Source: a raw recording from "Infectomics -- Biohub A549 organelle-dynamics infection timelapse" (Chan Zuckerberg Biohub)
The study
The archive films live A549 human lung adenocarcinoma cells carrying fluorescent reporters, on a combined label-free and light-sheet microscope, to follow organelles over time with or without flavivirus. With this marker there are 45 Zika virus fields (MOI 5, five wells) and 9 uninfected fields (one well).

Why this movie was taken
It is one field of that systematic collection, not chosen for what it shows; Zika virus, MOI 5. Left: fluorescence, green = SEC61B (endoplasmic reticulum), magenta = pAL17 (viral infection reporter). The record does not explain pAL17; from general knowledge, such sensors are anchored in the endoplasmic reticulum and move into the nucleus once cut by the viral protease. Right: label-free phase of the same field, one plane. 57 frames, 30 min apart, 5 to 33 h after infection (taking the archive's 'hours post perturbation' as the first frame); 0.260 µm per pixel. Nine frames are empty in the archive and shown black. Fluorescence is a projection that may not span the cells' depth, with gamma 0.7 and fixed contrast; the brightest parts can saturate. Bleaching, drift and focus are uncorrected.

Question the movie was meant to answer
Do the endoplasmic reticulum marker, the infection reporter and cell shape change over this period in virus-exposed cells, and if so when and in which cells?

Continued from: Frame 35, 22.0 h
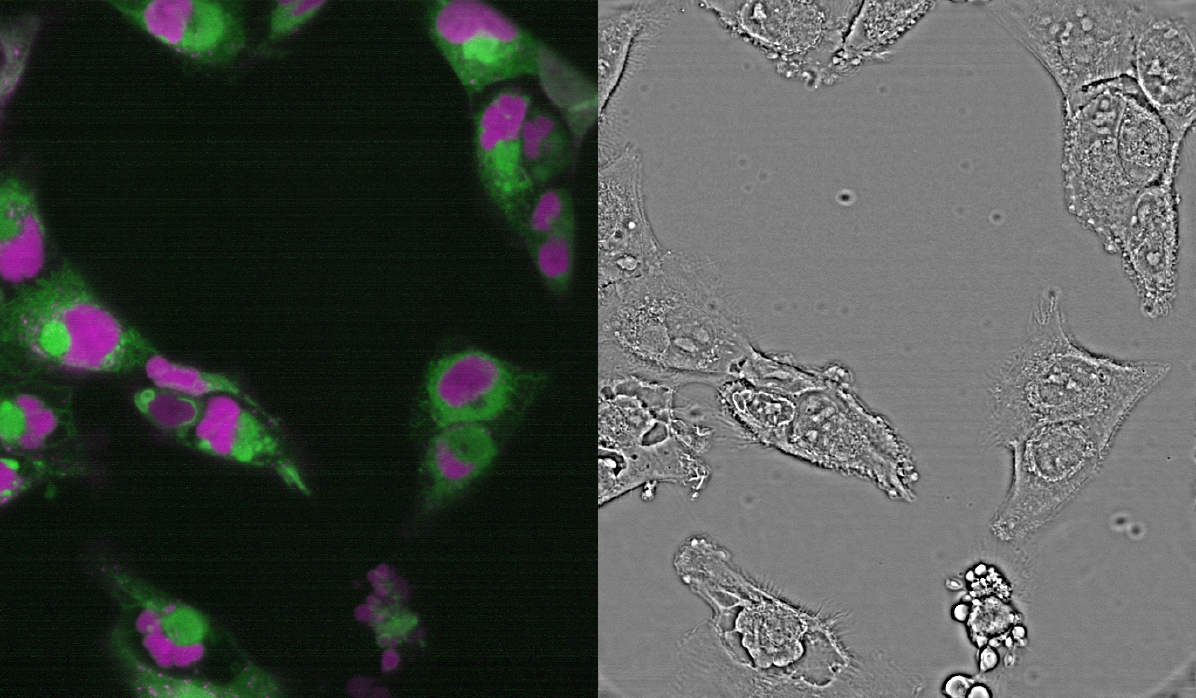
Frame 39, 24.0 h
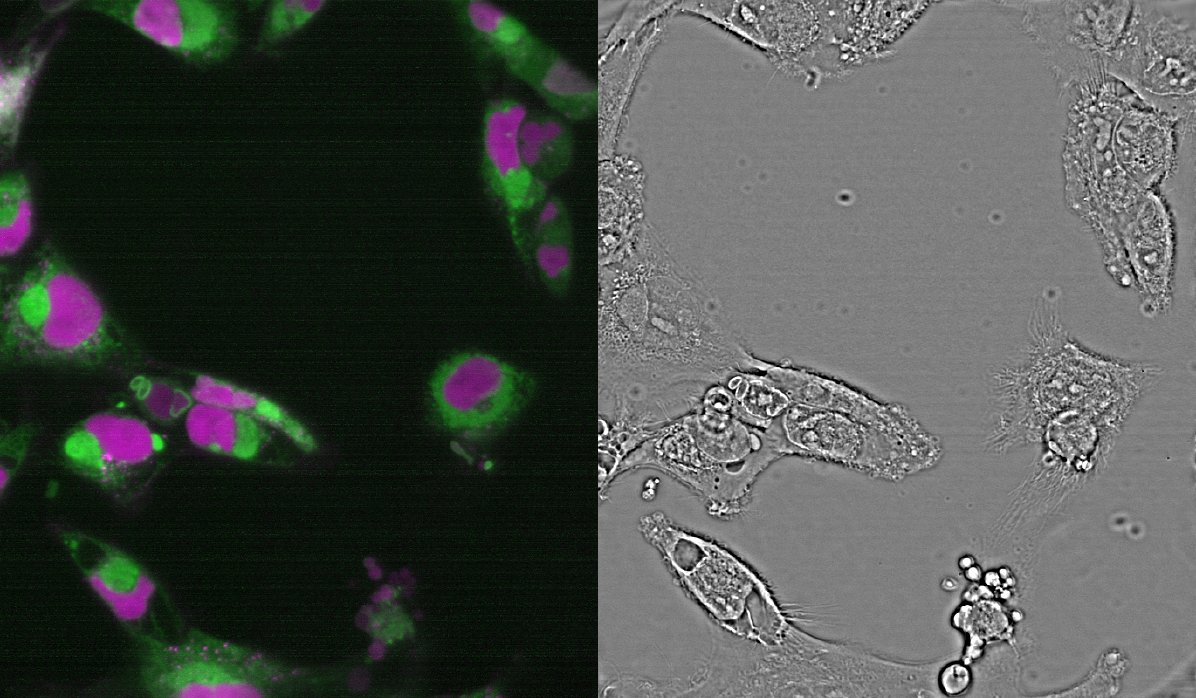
The compact cell collapses between 23.0 and 23.5 h, probably dying. Its tail retracts onto the star-shaped cell, leaving retraction fibres, and its distinct pAL17 nucleus gives way to a dim, mixed SEC61B/pAL17 remnant; by 24.0 h only SEC61B-bearing fragments remain beside a rounded phase body. The spindle cell's blebs held on to pAL17, so this rapid loss suggests membrane rupture, although the rounded cell could have left the fluorescence depth. It had accumulated nuclear pAL17 earlier, which fits virus-related death but does not prove it; the star-shaped cell stays spread.

Compact SEC61B masses now indent pAL17-rich nuclei in several cells, including one crawling in from the left cluster with clustered puncta. In other work, Zika replication vesicles and altered ER gather on one side of the nucleus, at the microtubule-organising centre, in about 80% of infected A549 cells by 24 h [PMC13288479], so these masses probably reflect the same response. The lower cell of the lower-edge pair becomes spindle-shaped, its nucleus cupping such a mass, and keeps large phase-clear spaces at both ends, favouring true vacuoles there; its former partner has moved off to the left edge. By contrast, a cell entering at the upper left has diffuse pAL17, so the reporter's state differs between cells. The ringed cell's nucleus stays dim as its rings fold.

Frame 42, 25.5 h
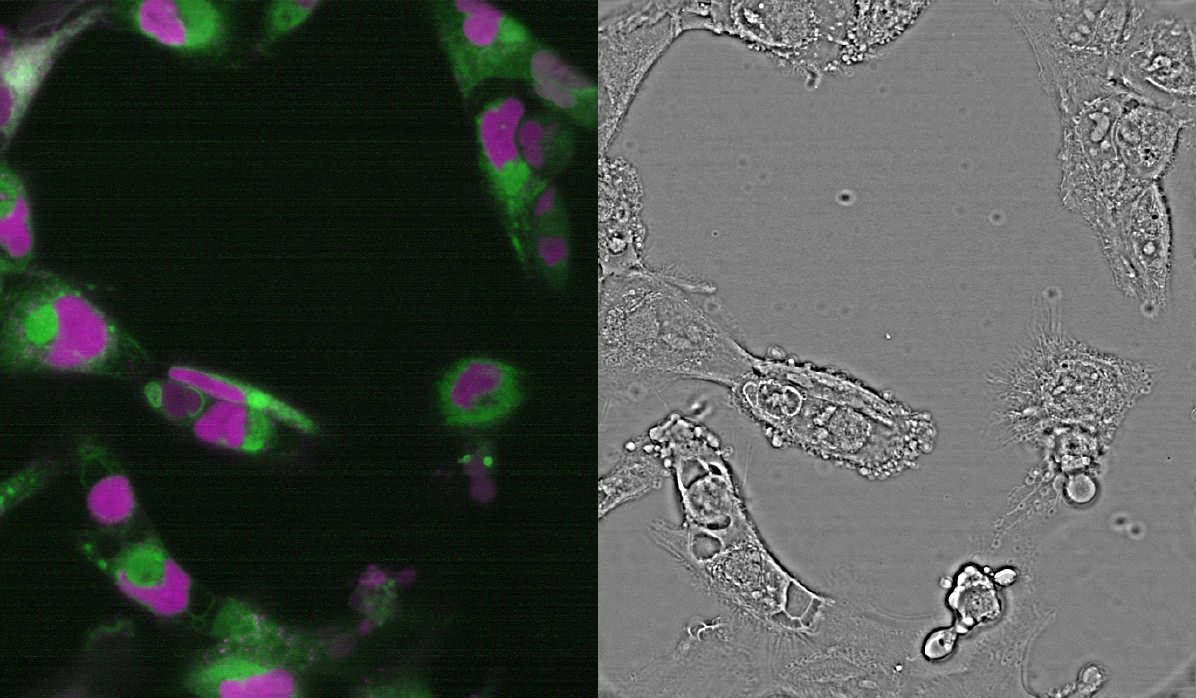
The cell that crawled in from the left cluster shows that violent blebbing can be survived here. It contracts abruptly by 24.5 h into a body ringed with large blebs, still blebs at 25.0 h, then stretches against the vacuolated spindle-shaped cell by 25.5 h. Blebbing of this kind usually means actomyosin pressure is detaching membrane from the cortex. Its nucleus keeps pAL17 throughout, arguing against rupture. Its compact SEC61B mass shrinks, then only thin strands around large phase-clear spaces are visible; the cell has changed shape so much that the mass may simply have moved out of the imaged depth.

The compact cell's remnant balloons beside the star-shaped cell, and dim pAL17 reappears there with SEC61B fragments. My inference of rapid reporter loss through rupture is therefore weakened, since some signal had probably left the imaged depth; death remains likely.

In the left cluster, the upper nucleus flattens into a rod and small blebs stud the group's edge. The ringed cell's nucleus stays dim.

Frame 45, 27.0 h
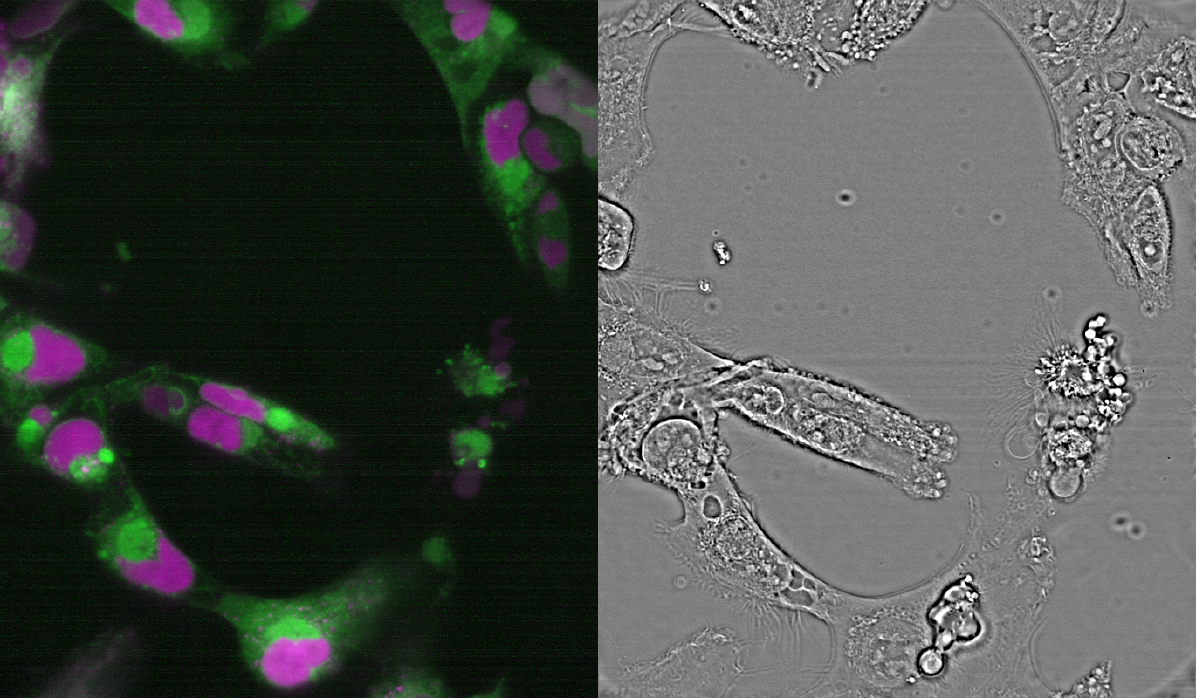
The star-shaped cell dies abruptly. At 25.5 h it is still spread with a pAL17-filled, though irregular, nucleus. By 26.0 h it is a blebbing mass with no distinct nucleus, and by 27.0 h SEC61B is left in a ragged clump while faint pAL17 lies in separate blebs. The blebbing and fragmentation suggest apoptosis. Its earlier perinuclear vacuolation and nuclear pAL17 fit Zika-related death, but the vacuoles had closed hours before, and its dying neighbour could also have contributed.

The cell that crawled from the left cluster regains a compact SEC61B mass with pAL17 puncta beside its nucleus by 26.0 h, so the mass I thought might have dispersed more likely left the imaged depth. Its large clear spaces shrink as it rounds beside an arriving cell, again showing that the swelling can reverse.

The left cluster's edge blebs largely subside. The ringed cell's nucleus stays dim; its remaining SEC61B ring surrounds a pAL17-positive spot, perhaps a nuclear lobe wrapped in ER.

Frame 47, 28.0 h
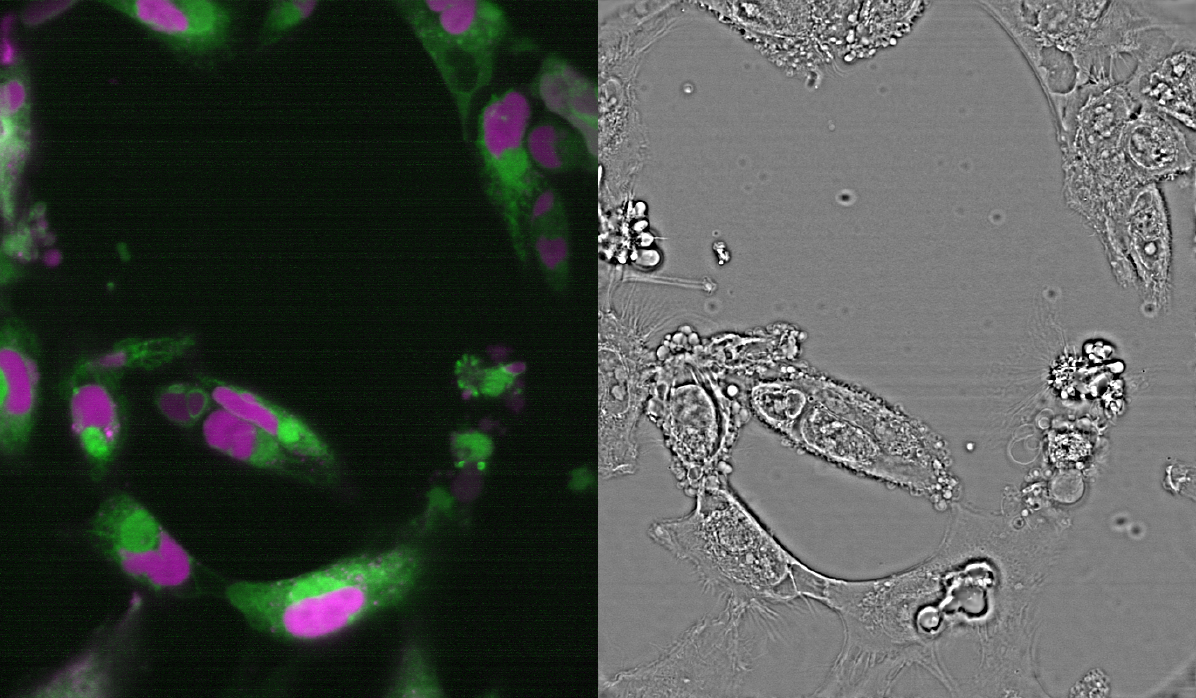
A further cell dies, this time at the left edge. At 27.0 h it is rounded but intact with pAL17 inside; by 27.5 h it is a mass of refractile blebs, and by 28.0 h SEC61B and pAL17 lie in scattered fragments. As with the earlier deaths, this suggests apoptosis, and its link to Zika is unproven.

The cell that crawled from the left cluster blebs again around its whole edge as it elongates, yet keeps a pAL17-filled nucleus and compact SEC61B mass, so it is strained but probably not ruptured. Beside it, a small pAL17-positive body with netlike SEC61B stretches out, possibly the arriving cell repositioned. The infection candidate's group loses its bridge to them.

Within that group, the ringed cell's SEC61B ring now clearly encloses signal as dim as its nucleus, strengthening the idea of a nuclear lobe or micronucleus wrapped in ER. A lower-edge cell with a very bright nucleus elongates; it is a later arrival from below, not one of the earlier pair, of which the lower became the vacuolated spindle cell. The spindle cell loses its large upper clear space, another reversal of swelling.

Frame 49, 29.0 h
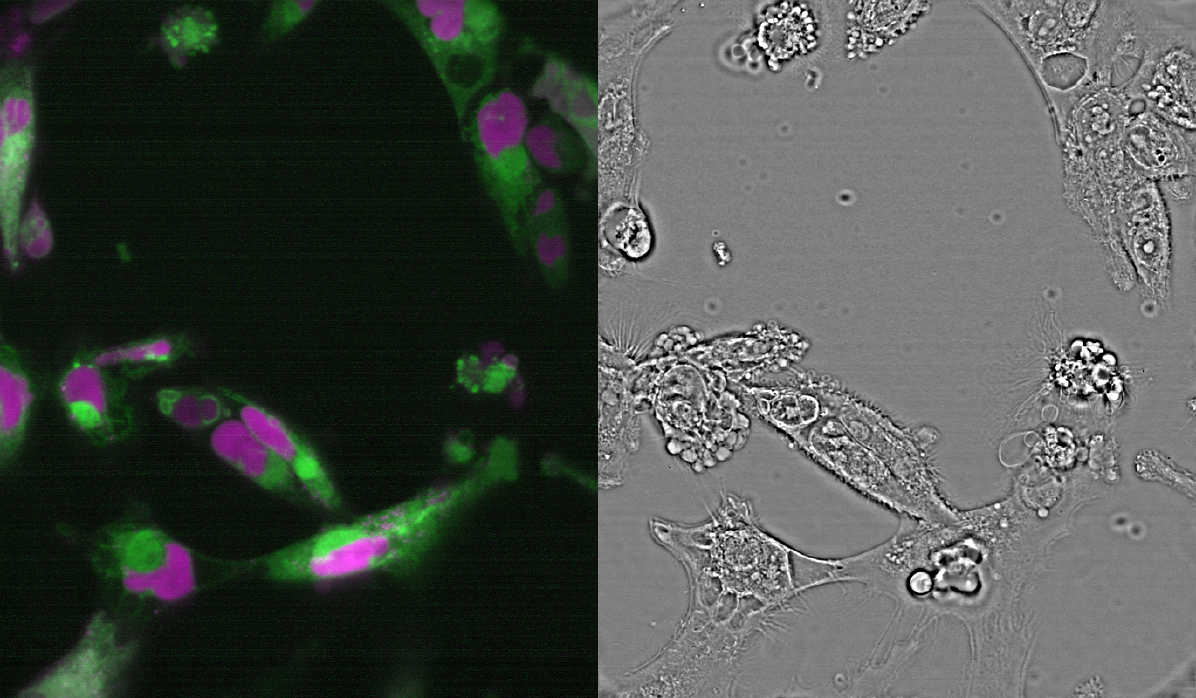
A cell at the top edge dies within about half an hour. At 28.0 h it still has a bright pAL17-filled nucleus above an already blebbed margin; by 28.5 h the nucleus is gone, and at 29.0 h a detached, blebbed sphere holds only globular SEC61B. Losing pAL17 so completely suggests the nucleus ruptured or left the imaged depth. Its filled nucleus fits infection, but does not establish why it died.

The left-edge cell's fragments draw together into a small, smooth-rimmed, refractile body holding dim pAL17 and SEC61B in separate compartments, with no spread cytoplasm. This looks like an apoptotic corpse, which supports its death.

The small body beside the crawling cell is a nucleated cell, with a full pAL17 nucleus and compact SEC61B mass at 28.5 h. The crawling cell's blebs enlarge and thin SEC61B strands enter that blebbed rim, yet its nucleus stays filled.

The ringed cell's enclosed spot now abuts its dim nucleus, favouring a lobe over a separate micronucleus. The vacuolated spindle cell separates from the crawling cell and becomes spiky, keeping its round SEC61B mass.

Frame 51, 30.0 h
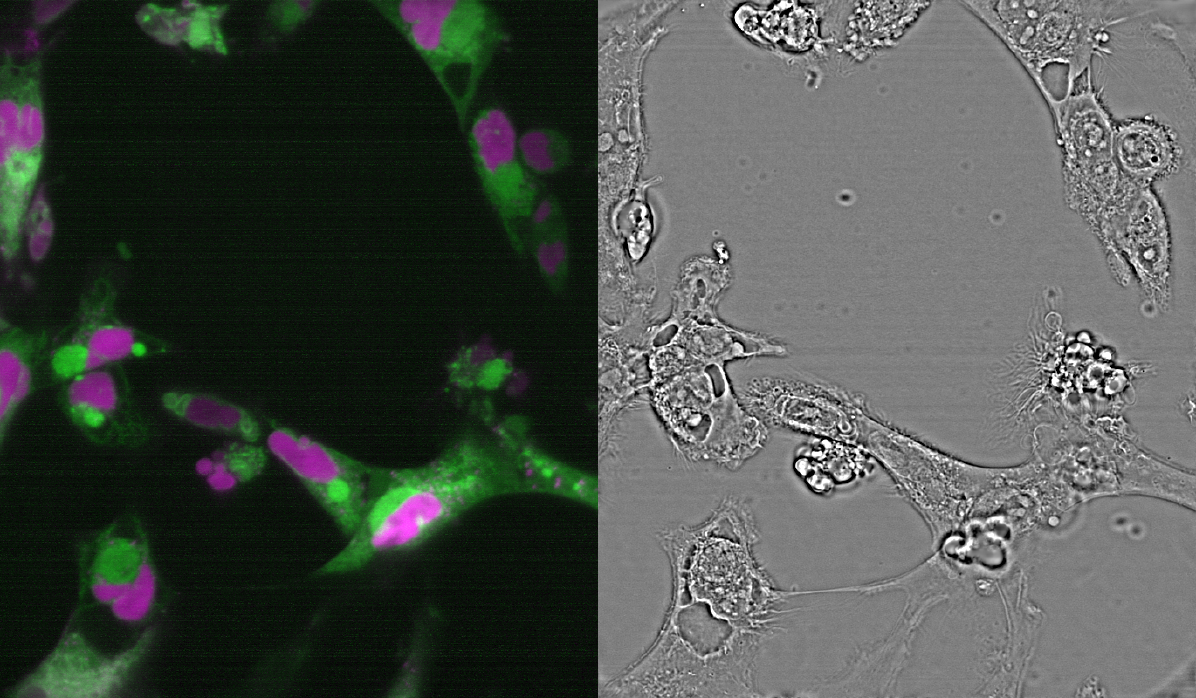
The infection candidate, the cell beside the ringed cell whose SEC61B condensed early, dies by what looks like apoptosis. At 29.0 h its two-lobed nucleus is large and filled with pAL17 against its SEC61B mass; by 29.5 h the cell is a refractile, blebbed ball with pAL17 condensed into a small body, and by 30.0 h that body has split into rounded pieces beside a ragged SEC61B clump. The retained reporter suggests the nucleus shrank and broke up rather than simply leaking. Nuclear pAL17 and ER condensation preceded this death by many hours, which fits infection. Its surviving neighbour, the cluster's upper cell, is equally bright and also has a compact SEC61B ball, yet stretches against the bright lower-edge cell, so these signs alone do not predict timing.

The ringed cell's enclosed spot now forms one elongated, dim nucleus with the rest, supporting a lobe; whether another cell encloses it remains unclear.

The crawling cell's blebs subside as it and its small neighbour spread again. A large clear space opens beside the vacuolated spindle cell's nucleus, perhaps a vacuole or an intercellular gap. Mixed pAL17 and SEC61B beside the top-edge remains weakens my claim of complete pAL17 loss there, unless another cell supplied it.

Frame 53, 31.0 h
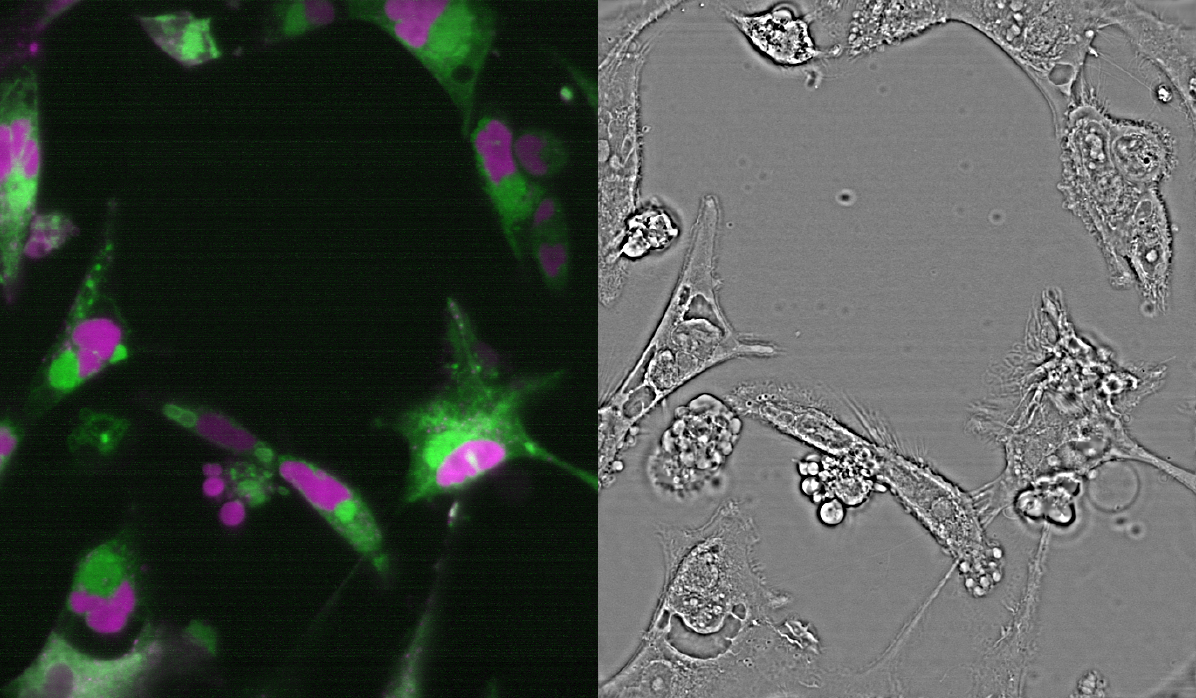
Death now reaches the pair made up of the crawling cell and its small neighbour. The crawling cell, which has stayed below its partner, has a full pAL17 nucleus at 30.0 h. By 30.5 h it is a blebbed mass with a small pAL17 remnant, and by 31.0 h only thin SEC61B netting shows inside a refractile ball. It had outlived earlier bouts of whole-edge blebbing, so this one crossed a limit they did not. Its partner keeps a bright nucleus and compact SEC61B mass while stretching into a spindle with clear spaces at both ends, so again similar reporter states precede different fates.

The bright lower-edge cell detaches from its neighbour and spreads several processes beneath or among the star-shaped cell's remains, whose SEC61B clump disappears there by 31.0 h; uptake of debris is possible, but so is displacement. A SEC61B streak sharpens across its nucleus, probably ER in a nuclear fold.

The detached neighbour stays intact but blebs at its trailing tip. The earlier apoptotic cell's pAL17 now sits in separate spheres, supporting nuclear fragmentation. The left-edge remains are still a small refractile body, as expected of a dead cell.

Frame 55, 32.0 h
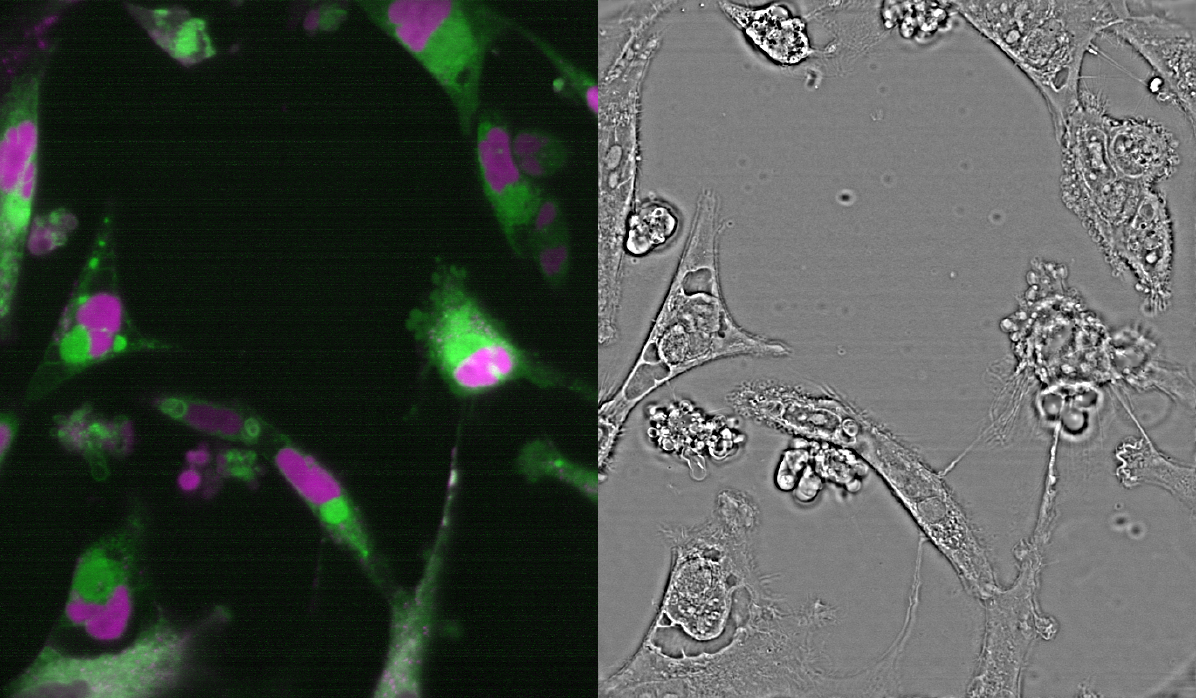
The bright lower-edge cell loses its hold on the substrate and may be starting to die. It is still spread at 31.5 h; by 32.0 h its processes have pulled in, leaving retraction fibres, and SEC61B-bearing blebs cover its upper margin. Strong actomyosin contraction probably drives this. Its nucleus is shorter but stays pAL17-filled with its SEC61B streak, so it has probably not ruptured, and others here have recovered from such blebbing. The dead spindle cell's refractile remains travel up with it, so they are stuck to it; it now lies where the star-shaped cell died, and the fate of that debris stays unclear.

Another top-edge cell, its margin already studded with blebs, becomes a blebbed ball by 31.5 h, probably another apoptosis. Its nuclear pAL17 was dim, though still about three times its cytoplasmic level, so a bright signal is not needed for death.

The crawling cell's surviving partner keeps enlarged clear spaces at both ends, while SEC61B masses indent its nucleus. The detached neighbour's tip blebs resolve, and the ringed cell survives with dim nuclear pAL17 and persistent rings.

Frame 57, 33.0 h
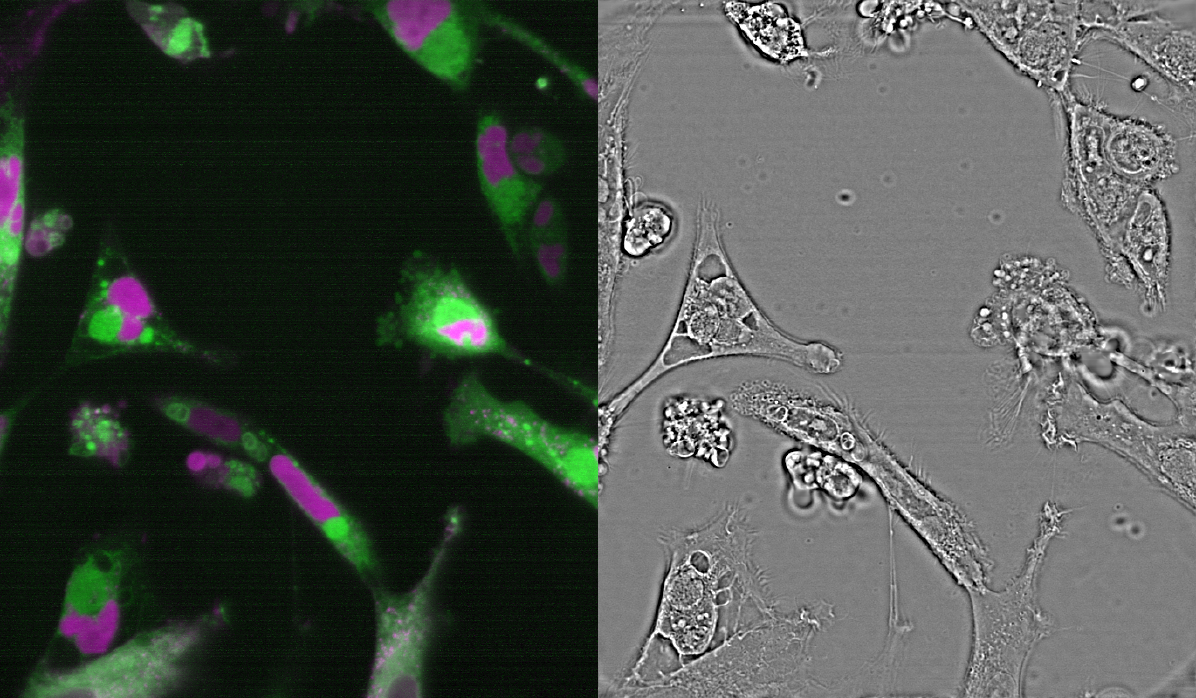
The bright lower-edge cell stays alive but strained, so its fate is unresolved when the movie ends. By 32.5 h its long link to the cell below has parted, leaving that cell with a shortened process, as expected when contraction pulls a tensed contact apart. By 33.0 h it is still blebbed and anchored by a SEC61B-lined tail, and its pAL17-filled nucleus looks smaller and more deeply notched by SEC61B, probably ER pressing into it. No nuclear break-up is visible.

The detached neighbour's nucleus stretches into a rod as the cell narrows, probably under mechanical strain, while the crawling cell's surviving partner broadens into a triangle and keeps its clear spaces. A cell with a large SEC61B mass and pAL17 puncta spreads in beside the blebbing cell.

Cells along the bottom still hold mostly cytoplasmic pAL17 and diffuse SEC61B, so reporter cleavage is not uniform. In three uninfected fields, all from one well, pAL17 stays mainly cytoplasmic to 33 h, and I see no compact ER masses or large vacuoles, while the cells spread to cover most of the field. Infection is therefore the likeliest cause of the combined changes here, although no single death can be assigned to it.

